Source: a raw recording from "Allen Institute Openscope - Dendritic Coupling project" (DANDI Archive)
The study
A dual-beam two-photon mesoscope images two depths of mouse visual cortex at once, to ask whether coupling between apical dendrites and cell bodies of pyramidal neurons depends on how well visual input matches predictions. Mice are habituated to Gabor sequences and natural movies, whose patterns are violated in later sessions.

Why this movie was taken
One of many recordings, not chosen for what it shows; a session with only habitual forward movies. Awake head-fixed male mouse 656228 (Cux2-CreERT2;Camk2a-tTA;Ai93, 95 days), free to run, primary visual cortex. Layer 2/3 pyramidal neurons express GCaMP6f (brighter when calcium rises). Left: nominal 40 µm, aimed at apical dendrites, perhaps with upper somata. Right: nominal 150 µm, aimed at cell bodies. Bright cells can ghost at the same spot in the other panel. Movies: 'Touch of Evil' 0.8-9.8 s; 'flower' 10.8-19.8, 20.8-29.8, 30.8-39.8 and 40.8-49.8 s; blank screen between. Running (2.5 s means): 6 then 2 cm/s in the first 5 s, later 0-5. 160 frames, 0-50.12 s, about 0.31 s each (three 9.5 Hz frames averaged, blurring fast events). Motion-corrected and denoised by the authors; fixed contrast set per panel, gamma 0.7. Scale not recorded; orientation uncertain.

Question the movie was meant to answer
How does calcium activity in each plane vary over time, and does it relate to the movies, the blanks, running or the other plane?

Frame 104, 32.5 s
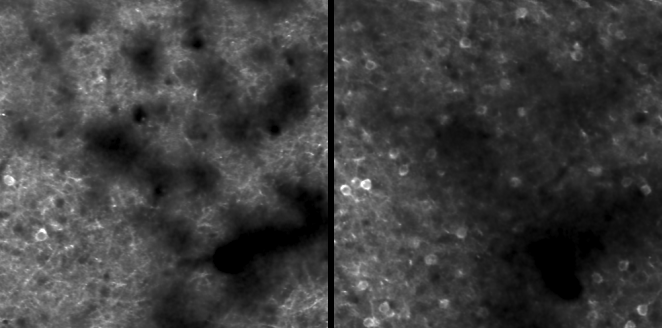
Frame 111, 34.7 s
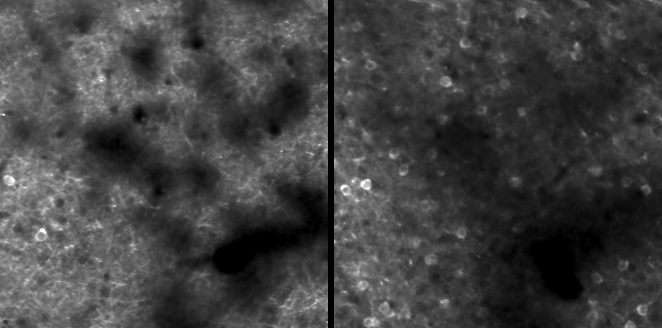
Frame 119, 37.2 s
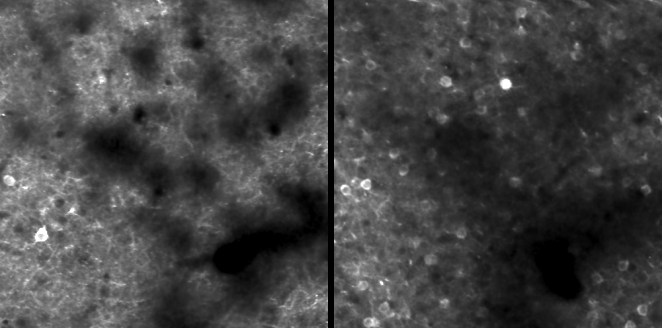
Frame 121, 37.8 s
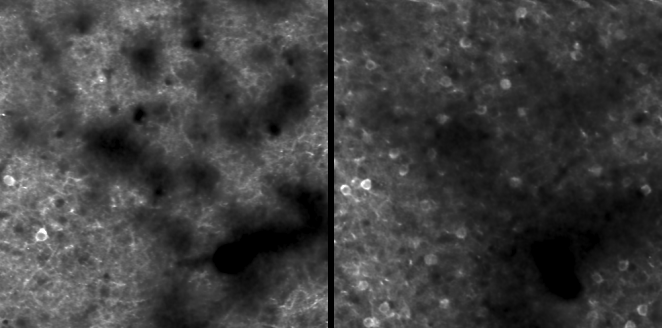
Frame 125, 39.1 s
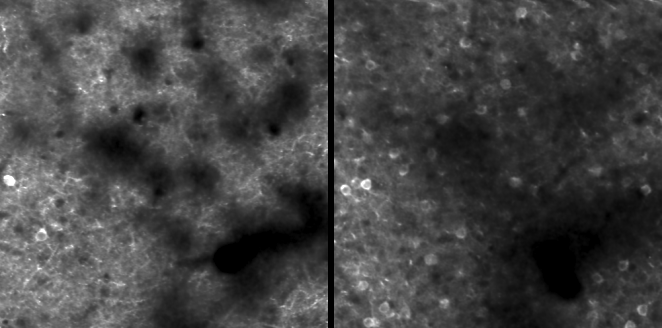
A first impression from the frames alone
The 'film-offset' shallow process also fires 2 s into a film, without its deep partner. Seen: a short shallow process and a deep spot light up together as the third and fourth flower showings end (about 39.8-40.0 and 49.8 s), which suggested one neuron responding to film offset. The isolated shallow spot bright at 32.5-32.8 s, early in the third showing, appears to sit at the same place, and the deep spot is not visibly bright then. In addition, the soma next to the deep spot brightens at 49.8-50.1 s but not at 40.0 s. Inference: the process is not selective for film offset, and the two structures can be active separately. That leaves either two cells that sometimes coincide, or one dendrite with a local event at 32.8 s that did not reach the deep part. The second reading bears directly on dendritic coupling. Position was matched by eye on contact sheets.

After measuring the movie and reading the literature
Mistaken identity: two separate spots, not decoupled dendrite
A tiny spot in the shallow brain image that seemed to fire without its deep partner is a different structure, about 250 pixels away, from the shallow one that really flashed with a deep spot as two of five films ended, so this clip gives no evidence that the two depths came uncoupled.

The claim is that a shallow process thought to signal the end of a film, together with a deep partner, also fired early in a film without that partner. If true it would touch the study's main question, whether apical dendrites can be active apart from their cell bodies. Two decisive tests, a structural z-stack and a whole-session event list, cannot be run here. What can be measured goes against the claim.

The bright shallow spot at 32.5-32.8 s is real. It sits at (193,93), measures about 4x3 pixels, and returns at the same pixels at 49.8-50.1 s, with frame shifts of at most 0.05 pixel. It also fires at 1.9 s, before any flower film.

But it joins only one of the two film endings on which the 'film-offset' label rests, and one of five in the clip. At 39.8 s it is silent, and no other process in the central upper field takes its place. The shallow structure that lights at both endings is a hook-shaped process about 250 pixels away, at (16,264). It moves with a small deep spot at (362,274): correlation 0.94, two of two events shared. Both are quiet at 32.5-32.8 s. So in this clip the real pair shows no uncoupling, though two events cannot prove it is one neuron, and it answered only two of four flower endings.

The reader's description of the deep spot fits two neighbouring deep structures instead. One, at (534,188), is active around 40 s only; the other, soma (514,180), fires strongly at 49.8 s and weakly at 39.7 s. The supposed single event is thus stitched from separate structures.

Some measurements point the other way. The upper spot does correlate with the deep spot (0.46, shift p 0.006), but entirely through the shared event at 49.8-50.1 s; without it the correlation is 0.05. Its best deep match across three events is weak, reached by 6% of shifted controls, and the positive control for that search is reached by 3%. Deep activity is so frequent that 82% of frames lie near a deep onset.

Averaging three frames could make separate events look simultaneous, and denoising could hide a weak deep event, but neither displaces a spot by 250 pixels. The structures were silent in two further movies of the same mouse, a weak test.

What remains is a small site of unknown identity with three sparse transients. A local dendritic event is not excluded, but nothing ties it to a cell body. In traced neurons such events are known and rare (PMC6821494; PMC6974354), so nothing new is left. I found no paper for this dandiset.

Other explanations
1. One dendrite with a local event at 32.8 s that failed to reach the proposed deep partner: not supported (about 3%). S1 shares 1 of 3 events with D1, 0 of 3 with D2 and 1 of 3 with D3, and misses D1's 40 s event.

2. S1 is a local dendritic event in a neuron whose trunk or soma lies elsewhere: not excluded, about 10%. The best deep match over all 3 events is z 4.6 at deep-local (205,10); 6% of shifted controls reach that, so it is weak rather than clearly absent. That spot is only z 2.1-2.8 at frames 104-105. The soma may be out of field.

3. Cross-plane ghost: under 3%. No z>5 signal in the small deep region at S1's position. The deep maximum within 15 px is 3.7-5.4 at S1 events, within the region's range (median 2.9, 95th percentile 9.4).

4. Motion, focus or splice artefact: under 5%. Shifts are at most 0.05 px and the site repeats 3 times.

5. Processing: three-frame averaging hides order within 0.3 s and can make separate events look simultaneous. The authors' denoising could remove a weak deep event. Neither moves a spot 250 px, so neither produced the mismatch; shrunken contact sheets matched by eye did (inference).

6. S1 responds to the film moment at 2 s: not supported, 1 of 4 flower showings.

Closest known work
Nearest: PMC6821494 (opened at passages): motor cortex, soma and dendrites imaged together. Most dendritic transients coincide with global events; independent ones are rare, and rarer in L2/3 dendrites than in L5 tufts. Same question, but there the dendrite is traced to its soma; here it cannot be. Nothing new is left once the mismatch is removed.

PMC6974354 (opened at passages): V1 L5 neurons. Almost all tuft events are seen in the soma; about 3% of tuft transients are branch-specific. Different layer, traced neurons.

PMC10860604 (opened at passages): predecessor study; notes somata and dendrites were not from the same neurons and reviews mixed evidence on coupling.

PMC10192216 (opened at passages): same mouse lines; says many dendritic segments identified likely include independently active segments of the same neurons.

PMC8979587 (not opened, abstract only): branch-specific failure of back-propagating calcium in L2/3 cells.

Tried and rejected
S1 at the 39.8 s end: absent. Another central-upper process as the offset structure: none. Whole-deep-plane partner search: S1 best z 4.6 (6% of shifts reach it); positive control S2 finds D1 at z 32.3, but 3% of shifts reach that and the sampled null maximum is 48.6, so the control is only modestly beyond chance by this measure; the S2-D1 trace correlation is the stronger evidence. Deep edge spot at deep-local (10,163) is active at frames 103-105 but not at 7 or 159-160. Ghost test: negative. Motion: none. Same-mouse movies: silent. Census: 82% of main-movie frames lie within one frame of a deep event onset, only 4 of 130 small shallow events lack one, and several shallow-deep site pairs share two or more onsets within one frame, most of them repeats of one deep event pair. This also weakens any claim that S2 and D1 are one neuron.

